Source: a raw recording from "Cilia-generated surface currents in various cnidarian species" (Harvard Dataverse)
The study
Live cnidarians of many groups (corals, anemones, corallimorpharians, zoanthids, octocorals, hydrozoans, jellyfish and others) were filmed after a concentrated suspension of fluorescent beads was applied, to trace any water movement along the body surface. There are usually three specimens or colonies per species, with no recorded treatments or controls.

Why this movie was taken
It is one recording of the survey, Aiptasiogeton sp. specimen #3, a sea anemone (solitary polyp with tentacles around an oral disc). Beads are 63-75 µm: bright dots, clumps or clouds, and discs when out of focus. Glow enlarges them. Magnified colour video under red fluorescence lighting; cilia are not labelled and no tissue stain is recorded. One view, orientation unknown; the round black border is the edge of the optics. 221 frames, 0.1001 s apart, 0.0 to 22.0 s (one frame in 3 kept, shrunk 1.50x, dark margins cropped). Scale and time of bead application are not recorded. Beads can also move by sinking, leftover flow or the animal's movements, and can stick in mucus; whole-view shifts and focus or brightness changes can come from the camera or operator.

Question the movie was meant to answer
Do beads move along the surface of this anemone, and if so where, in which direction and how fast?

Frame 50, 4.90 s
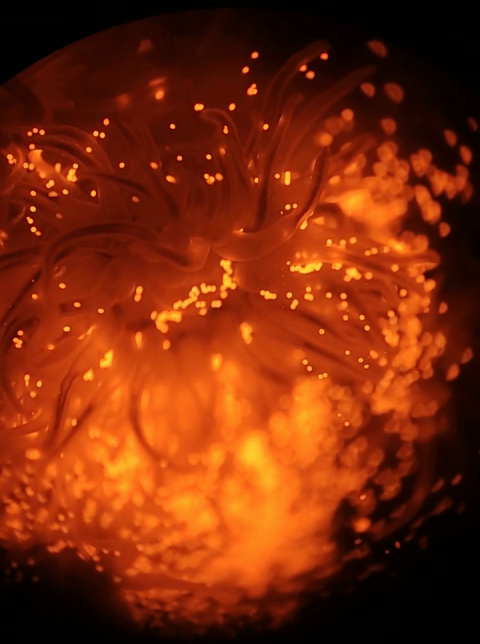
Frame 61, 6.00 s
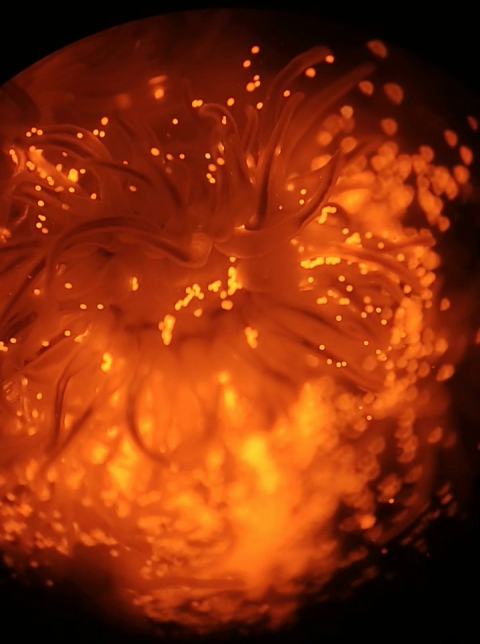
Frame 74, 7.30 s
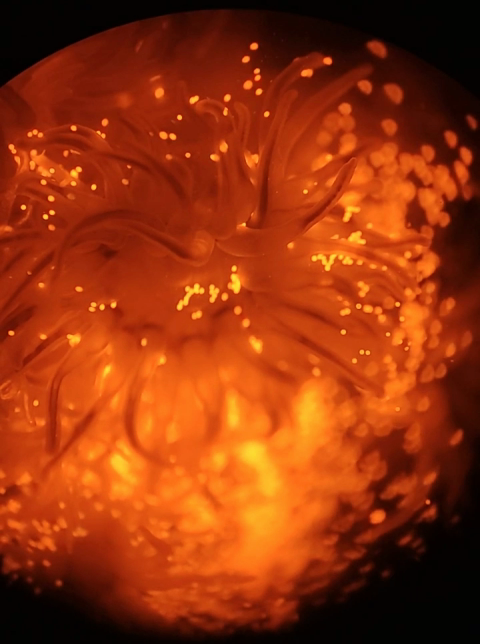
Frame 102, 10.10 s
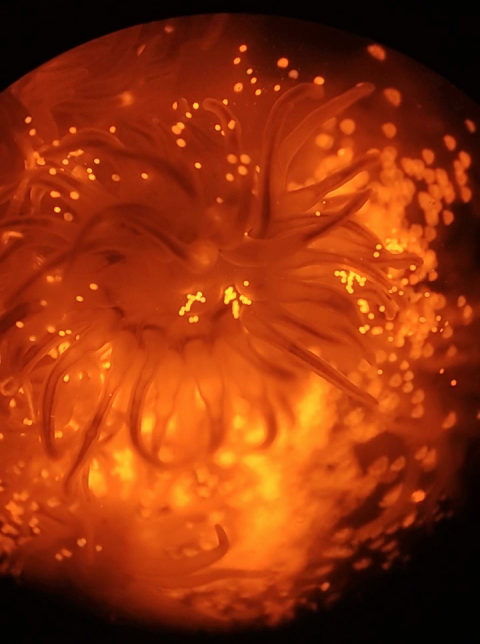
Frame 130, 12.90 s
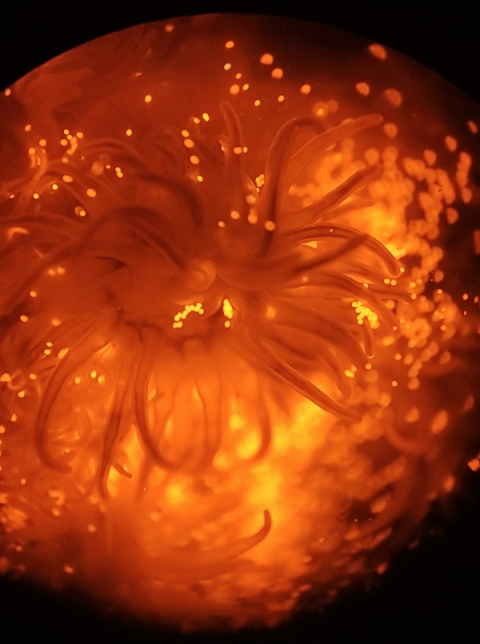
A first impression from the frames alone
A bead cluster apparently leaves the tentacle tips as one packet and stays behind as the crown swings: a possible completed shedding event. Seen: a star-shaped cluster hardly moves at 7.3-8.1 s, then travels outward at about three bead widths per second until about 10.0 s, joining or passing close to a second cluster. It then stops abruptly and stays within about a bead width until about 12.9 s, blurring beside the heap of out-of-focus beads. Tentacles around it keep swinging, and the lower cluster on the same flank follows that swing. Inference: the mucus-bound packet has left the animal, whereas the lower cluster is still tethered. The notes describe the lower cluster and the general stop at 7-8 s. This packet is a late exception and may be the only place where the end point of clearing is visible.

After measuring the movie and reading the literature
Bead clump slides outward and may leave tentacles
A clump of stuck-together beads slid outward along an anemone's tentacles, slowed, blurred and stayed put for about two seconds while nearby tentacles swung past, but it later shifted in step with one tentacle, so whether the animal had really let it go is unproven.

An anemone dusted with beads has to move them somewhere. Whether this clump truly left the animal could not be tested: there is no side view, no depth measure, and no label of mucus or cilia. One available test came out mixed.

What is seen is clear. Between 8.3 and 9.7 s a cluster of touching beads travels outward along a tentacle at about 22 px/s, roughly 3.5 bead widths per second. It slows over the next second. From 10.7 to 12.9 s it moves 4.6 px, while the neighbouring tentacle tip moves 26.7 px, two single beads beside that tip 21-26 px, the lower cluster 27.7 px and the outer heap 1.3 px. A brightest-pixel centroid that uses no tracking agrees. Its edges blur while the lower cluster stays sharp, so the lens did not change.

Two results speak against a clean release. From 13.3 to 14.9 s the bright patch shifts about 8 px in the same direction as the neighbouring tip. That could be tethering, a push, or the tentacle covering part of it. Direct template matches also weaken after 10 s. I therefore put detachment at about 55%, with a still-held packet as the main rival. Release from a tip itself is not shown, since the packet lies beside tentacle shafts.

Three packets were followed in two specimens. All three moved outward and blurred. Only this one clearly stayed while neighbours swung. An earlier row-shaped packet slowed near the same place, but crept on as its tentacle moved and then shifted with that tentacle. In specimen 1 a lobe tore from the disc raft and lost focus while the raft stayed sharp; it then moved less than one nearby tentacle, but inside a diffuse glow. Specimen 2 and the second take of specimen 3 show outward rafts without a clear release. So the claim that this is the only visible end point is too strong, and so is any claim that shedding is general.

The source paper (PMC13111671) describes stellar currents in this genus, yet its Fig. 7 caption groups Aiptasiogeton as mouthward. Over whole recordings, outward bead tracks outnumbered inward ones in four of four, but the main movie lost this after 10 s, and tissue motion was not subtracted. This is a lead only.

Particle shedding in mucus is known in corals (PMC8795188). What remains new is one packet followed to a possible end point in this anemone, with moving and stationary beads in the same frames as controls. The likeliest reading is ordinary surface cleaning.

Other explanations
1. Still held or pushed by a tentacle, for example tentacle B or a hidden one. For: the patch shifts with tip B at 13.3-14.9 s, and the earlier row patch shifts with tip A. Against: 2.2 s with tip B moving 26.7 px and the packet 4.6 px. About 30%.
2. Identity swap: different beads exposed after 10 s. For: the outline changes at frames 98-106 and a second chain is near. Against: frame-to-frame match of at least 0.95 through the slowing. About 10%.
3. Camera or focus artefact. Against: heap 1.3 px, lower cluster sharp. Under 5%.
Separate question, the motor: passive sliding or sinking off a tilted crown instead of ciliary carriage. It fits with detachment too and is not excluded; cilia are unlabelled.

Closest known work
Nearest opened: PMC13111671 (passages), same dataset and genus; reports surface bead currents, inward and outward. Left as new: one packet followed to a possible end point outside the crown.
PMC8795188 (opened, passages): the coral Stylophora traps particles in mucus strands, some sloughing off and some staying attached; same kind of shedding, different animal, no packet tracked along tentacles.
PMC9473484 (abstract only): sponges shed particle-laden mucus.
PMC13319206 (opened, keyword passages): black-coral ciliary flow; nothing on tip shedding in the passages returned.
PMC11816139 (opened, one passage): Exaiptasia eating plastic; no surface clearing in that passage.
From memory, unchecked: classical accounts of anemones carrying debris to tentacle tips by cilia. Five searches found no open text of these.

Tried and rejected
Rejected: the claim that this is the only place where clearing can be seen to end; two other packets move outward and blur, though neither proves release.
Withdrawn from my first draft: that the earlier packet "does the same" as this one; a check shows no decoupling from tip A.
Tracker faults: first tip-A tracker slipped, re-seeded; first disc-raft tracker in specimen 1 drifted onto bare tissue, replaced (the raft left behind stays sharp, 39-41, while the lobe falls from 27 to 7). The tip-B template lies on the shaft just behind the tip. Bead b1 moves onto tip B before frame 108 and is a control only after that. Direct templates jump to wrong places after about frame 136 in several settings.
Data handling: one frame in 3 kept and 1.5x shrinkage cannot create 31 px of travel or differential motion within a frame. The single projected view and occlusion by tentacle B could mimic the stop, the blur or the later shift. The excerpt does not show the packet's final fate: by frames 152-175 it is a diffuse glow.

